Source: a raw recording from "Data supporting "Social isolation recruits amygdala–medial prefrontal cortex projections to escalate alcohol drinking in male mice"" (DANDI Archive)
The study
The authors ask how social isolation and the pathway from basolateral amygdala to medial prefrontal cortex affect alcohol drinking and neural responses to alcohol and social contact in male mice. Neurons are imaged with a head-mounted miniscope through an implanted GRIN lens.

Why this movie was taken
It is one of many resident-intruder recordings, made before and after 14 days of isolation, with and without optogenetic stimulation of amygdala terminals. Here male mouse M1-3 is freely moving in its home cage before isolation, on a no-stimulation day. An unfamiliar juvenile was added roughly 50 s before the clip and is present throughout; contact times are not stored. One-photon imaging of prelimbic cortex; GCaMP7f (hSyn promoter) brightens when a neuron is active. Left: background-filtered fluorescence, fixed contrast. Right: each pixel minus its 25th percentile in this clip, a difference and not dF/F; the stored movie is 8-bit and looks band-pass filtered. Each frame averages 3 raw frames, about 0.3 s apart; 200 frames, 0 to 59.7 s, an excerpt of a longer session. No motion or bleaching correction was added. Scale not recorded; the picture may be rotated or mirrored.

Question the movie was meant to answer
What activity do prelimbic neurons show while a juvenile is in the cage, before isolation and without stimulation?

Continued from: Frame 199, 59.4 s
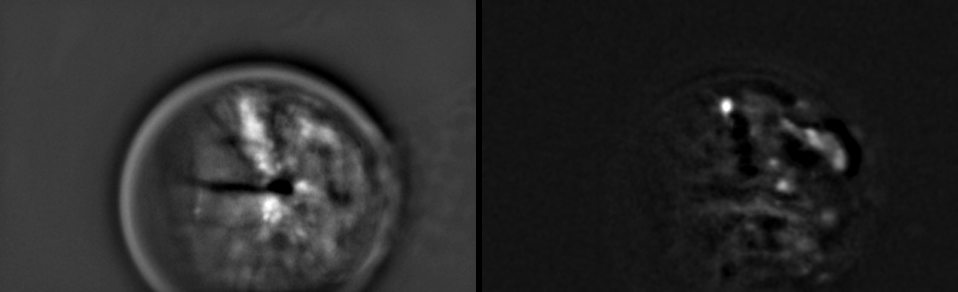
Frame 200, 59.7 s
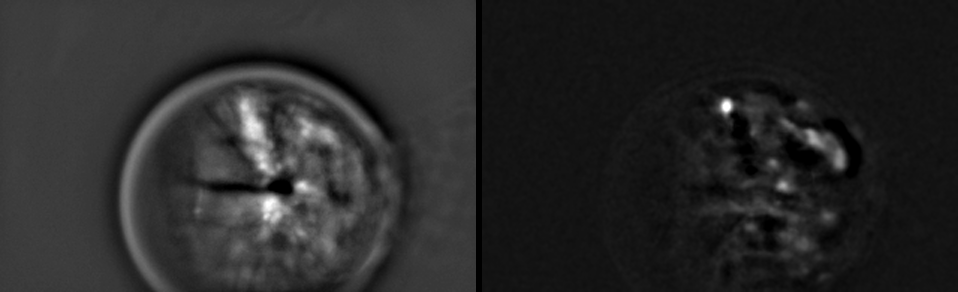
The prelimbic network changes little in this last 0.3 s, so the clip ends with much the same small set of neurons active. The cell at the upper end of the column stays the brightest and still gains slightly, so calcium entry has not yet fallen behind clearance. The two compact cells on the lens-edge side of the vessel's tip roughly hold; for them, GCaMP7f decays too slowly for this interval to separate continued spiking from the tail of a burst that has just ended.

A small spot below the vessel, at the site of the cell that fired at about 6.3 and 37 s, strengthens for the third frame running with almost no displacement, so that neuron is probably starting to fire again. The lens-edge patch and its lobe also persist. The dark areas near the column's foot shrink slightly as faint streaks by the vessel shift, so a small movement or focus change probably contributes to that apparent loss, and I would not read it as inhibition being lifted. The active group was still bright when the clip stopped, so the duration of its activity is unknown.

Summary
Prelimbic neurons receive excitation from the basolateral amygdala, among other inputs, and are restrained by local interneurons. Spiking admits calcium, which GCaMP7f reports with a lag. Activity here was sparse and turned over continually. At 0.0 s, cells fired on both sides of the presumed vessel. From about 3–4 s a neighbouring pair above it built up calcium, probably joined by a third cell by 8.1 s, while one cell below the vessel fired at about 6.3 s. Column cells fired around 10–11 s and again by 21.0 s, while a patch on the quiet side rose at 24.3–27 s. At 28.8–31.5 s an upper column cell and a distant deep cell rose together, then declined nearly in parallel. Cells around the vessel's tip followed at 34–43 s, then a pair near the upper lens edge. A broad lens-edge signal from 50.4 s may be optical. The upper column cell fired again and was still bright at 59.7 s. Most signals took about 3–9 s to halve, so calcium clearance was slow and brightness outlasted any proof of firing. Brain movement complicated several onsets.

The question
Partly. With a juvenile present, before isolation and without stimulation, prelimbic neurons showed largely asynchronous activity in small, changing subsets. Close neighbours sometimes rose together or in sequence, but often diverged; I saw no convincing network-wide rise. The clearest evidence is the pair above the vessel at 3–7 s, the column leader at 19.2–21.0 s, the cells below the vessel's tip at 34–43 s and the upper column cell at 28.8–31.5 and 57.6–59.7 s, all of which rose through shifts too small or too changeable to explain them. The movie cannot say whether any activity was social: contact times and a juvenile-free baseline are missing. Nor can one unstimulated, pre-isolation clip reveal effects of isolation or amygdala input.

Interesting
1. Neighbours were recruited in steps (32.4–37.2 and 41.1–48.0 s), and the same sites were recruited more than once: one cell below the vessel at about 6.3 and 37 s, and probably at the end, and one at the upper column at 30.6 and 59 s. This could reflect shared input or local excitation. I am fairly sure of the staggered starts and repeats, but not of the cause. Rises were grouped more unevenly in time than in shuffled data, but tissue shifts may inflate this. Motion correction and source extraction would test clustering; two-photon holographic stimulation of single cells would test local influence.

2. Cells stayed bright for seconds. One explanation is prolonged firing that holds social or behavioural information. Another is slow clearance, since the indicator itself buffers calcium, and added buffer slows calcium kinetics in other neurons (PMC2034355). The second gains weight because one cell halved in about three seconds after both of its bursts, and slow decays also appear in two other recordings of this dataset, one of the same mouse and one of another. Deconvolution calibrated by simultaneous electrophysiology, aligned to behaviour video, would separate them.

3. The number of bright sites fell from about 14–16 at a time in the first 18 s or so to about 5 after 54 s, both above and below the vessel, perhaps adaptation to the juvenile. My confidence is low, because bleaching, focus drift and chance could contribute. Counting transients through the whole session, including before the juvenile entered and with an empty-cage control, would test it.

